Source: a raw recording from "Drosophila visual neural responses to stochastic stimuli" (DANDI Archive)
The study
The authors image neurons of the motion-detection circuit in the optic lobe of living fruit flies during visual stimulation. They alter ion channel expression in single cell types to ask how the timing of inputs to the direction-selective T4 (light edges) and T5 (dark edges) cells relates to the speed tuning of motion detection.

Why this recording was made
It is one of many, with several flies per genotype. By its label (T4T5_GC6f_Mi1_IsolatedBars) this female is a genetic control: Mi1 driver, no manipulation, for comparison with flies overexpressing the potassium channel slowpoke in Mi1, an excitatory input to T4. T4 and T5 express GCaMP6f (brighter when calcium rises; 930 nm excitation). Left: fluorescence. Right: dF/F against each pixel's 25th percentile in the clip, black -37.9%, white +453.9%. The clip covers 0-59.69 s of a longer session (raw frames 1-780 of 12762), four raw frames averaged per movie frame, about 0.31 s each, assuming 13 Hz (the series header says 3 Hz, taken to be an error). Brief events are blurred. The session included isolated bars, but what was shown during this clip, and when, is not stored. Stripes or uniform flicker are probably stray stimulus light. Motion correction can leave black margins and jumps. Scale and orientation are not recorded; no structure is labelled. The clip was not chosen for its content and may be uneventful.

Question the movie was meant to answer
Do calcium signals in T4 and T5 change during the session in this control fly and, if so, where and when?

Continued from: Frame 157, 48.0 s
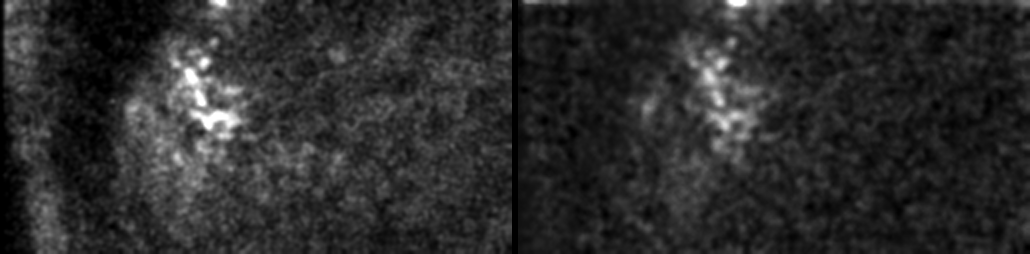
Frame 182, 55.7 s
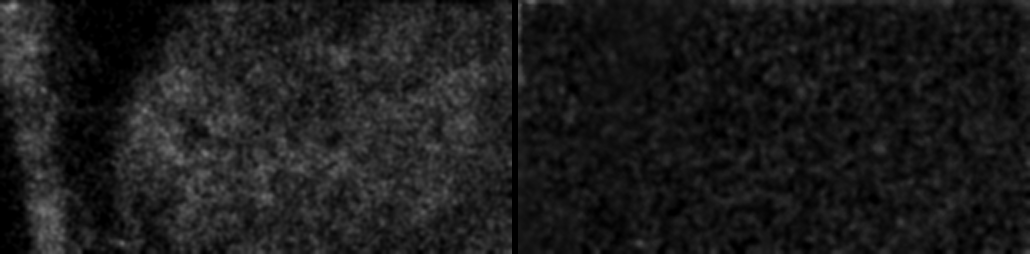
The T4/T5 processes shut down within about 1.2 s of the fourth burst's last surge and appear to stay at rest for more than six seconds. By 49.2 s the scattered puncta near the rounded margin, the saturated spot at the edge of the view and the rise along the margin are all back at noise level. Such a fast, complete return fits calcium entry stopping and GCaMP6f clearing, with no lingering activity. The uniform glow also fades to its starting level by about 50.5 s and stays there, so the display is probably dark again, as it seemed to be between the second and third strong bursts. Those dark intervals are the quietest for these cells.

A small dark hole beside the former clump persists in resting fluorescence through 55.7 s. It therefore lacks indicator rather than holding silent T4/T5 terminals, which supports an unlabelled neurite, though a trachea is also possible.

The strip stays quiet too. Earlier onsets were spaced 9.5 to 12.6 s apart, apart from the short gap between the weak response at 8.6 s and the burst at 11.4 s, so with the last at 45.8 s the present silence does not yet show that the sequence has stopped.

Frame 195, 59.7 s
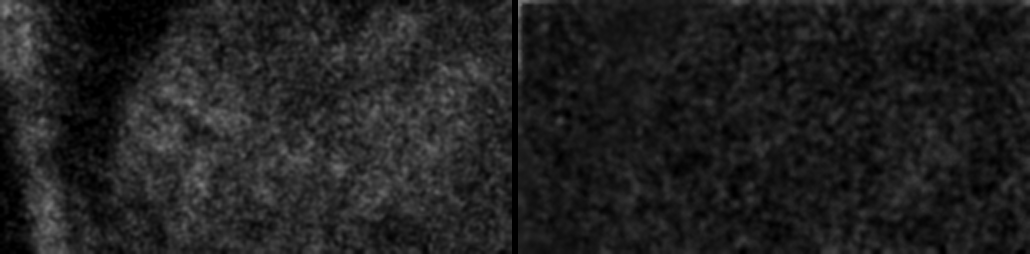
The T4/T5 processes fire another weak response, then return almost to rest. They are quiet through 57.5 s. At 57.8 s calcium begins to rise in an oblique patch in the far part of the neuropil, strongest at 58.2 s. By 58.5 s this patch spreads inward and a second, separate band appears near the opposite edge. By 58.8 to 59.1 s the first patch has faded while the second holds a compact bright clump, probably boutons, with a faint oblique extension. Only a trace is left by 59.7 s. The near end of the strip brightens slightly too, at 58.5 to 58.8 s, while the margin shows no clear rise.

The rises stay local and follow one another, so calcium entry is likelier than movement. The sequence resembles the weak response at 8.6 to 10.5 s, which also began in the far part, involved the strip's near end within about 0.3 s and was followed by a deep patch. In both cases the faint uniform glow starts to return, so a brightening display may drive them. Two staggered sites could be two layers, or columns crossed in turn. The weakness suggests a less preferred direction, a gradual change, or active cells mostly out of view.

The onset comes 12.0 s after the fourth strong burst began at 45.8 s, close to the 12.3 s before it, which fits a timed stimulus sequence.

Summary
T4 and T5 compare differently timed inputs to detect moving light and dark edges, then pass direction-selective signals to lobula plate layers. In this control fly, their GCaMP6f-labelled processes rested near baseline and fired in four strong waves and two weak responses. A weak response at 8.6–10.8 s began in the far neuropil and the strip. The first strong wave (11.4–14.2 s) ran from the rounded margin through a deep oblique band to the far side; sustained calcium then built at the margin and strip, peaking near 18 s and fading by 23.4 s. The second (23.7–26.5 s) took the same route. The third (33.5–36.0 s) and fourth (45.8–48.3 s) ran the opposite way. A weak response at 57.8–59.4 s resembled the opening one. Individual sites stayed above half their peak for about 0.6 s. Edges or bars crossing retinotopic columns would explain the waves, but the stimulus is unknown, and layers, compartments and T4 versus T5 could not be identified directly.

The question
The movie answers this clearly for whether, where and when calcium changed, but only partly for which cells. Calcium rises sharply and locally along one route at 11.4–14.2 and 23.7–26.5 s, along another at 33.5–36.0 and 45.8–48.3 s, and weakly at 8.6–10.8 and 57.8–59.4 s. The frames at 33.5 and 45.8 s show onsets in both raw fluorescence and dF/F. Tissue shifts are far too small to explain such relays. Four other flies from the dataset (three controls and one with slowpoke in Mi1) are also active at about 24, 34 and 46 s, and most near 12 and 58 s, so a shared stimulus schedule is much likelier than spontaneous firing. A slow, uniform offset at about 9–25 and 35–49 s is equally large in the unlabelled gap and is probably stray stimulus light, not calcium. One minute of one control fly cannot show a trend across the session, speed tuning or any effect of slowpoke.

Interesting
First, the strong sweeps came in two opposite directions, each seen twice, and the two of each pair overlapped in space. Opposite stimulus directions, perhaps recruiting differently tuned layers, could explain this. I am confident of the reversal, but unsure of the layers. Aligning stimulus records with responses and co-labelling the layers would test it.

Second, the uniform offset appears with the first and third strong waves and disappears with the second and fourth. If it is stray light, each pair holds one light edge and one dark edge moving the same way. T4 and T5 prefer opposite edge polarities but share layers by preferred direction [PMC5582866], which would explain overlapping routes. Confidence is moderate; stimulus records, or imaging T4 and T5 separately, would decide.

Third, the strip fired with the first and third waves, in opposite orders along its length, and briefly in the weak responses, but not with the second or fourth. That pattern suits T4 dendrites in the medulla, with T4 fibres crossing the gap. It also held sustained activity with the margin at 15–21 s, perhaps tonic drive by a bright display. Confidence is moderate; tracing sparsely labelled T4 cells, and recording in darkness with a calcium-insensitive red marker, would test both.

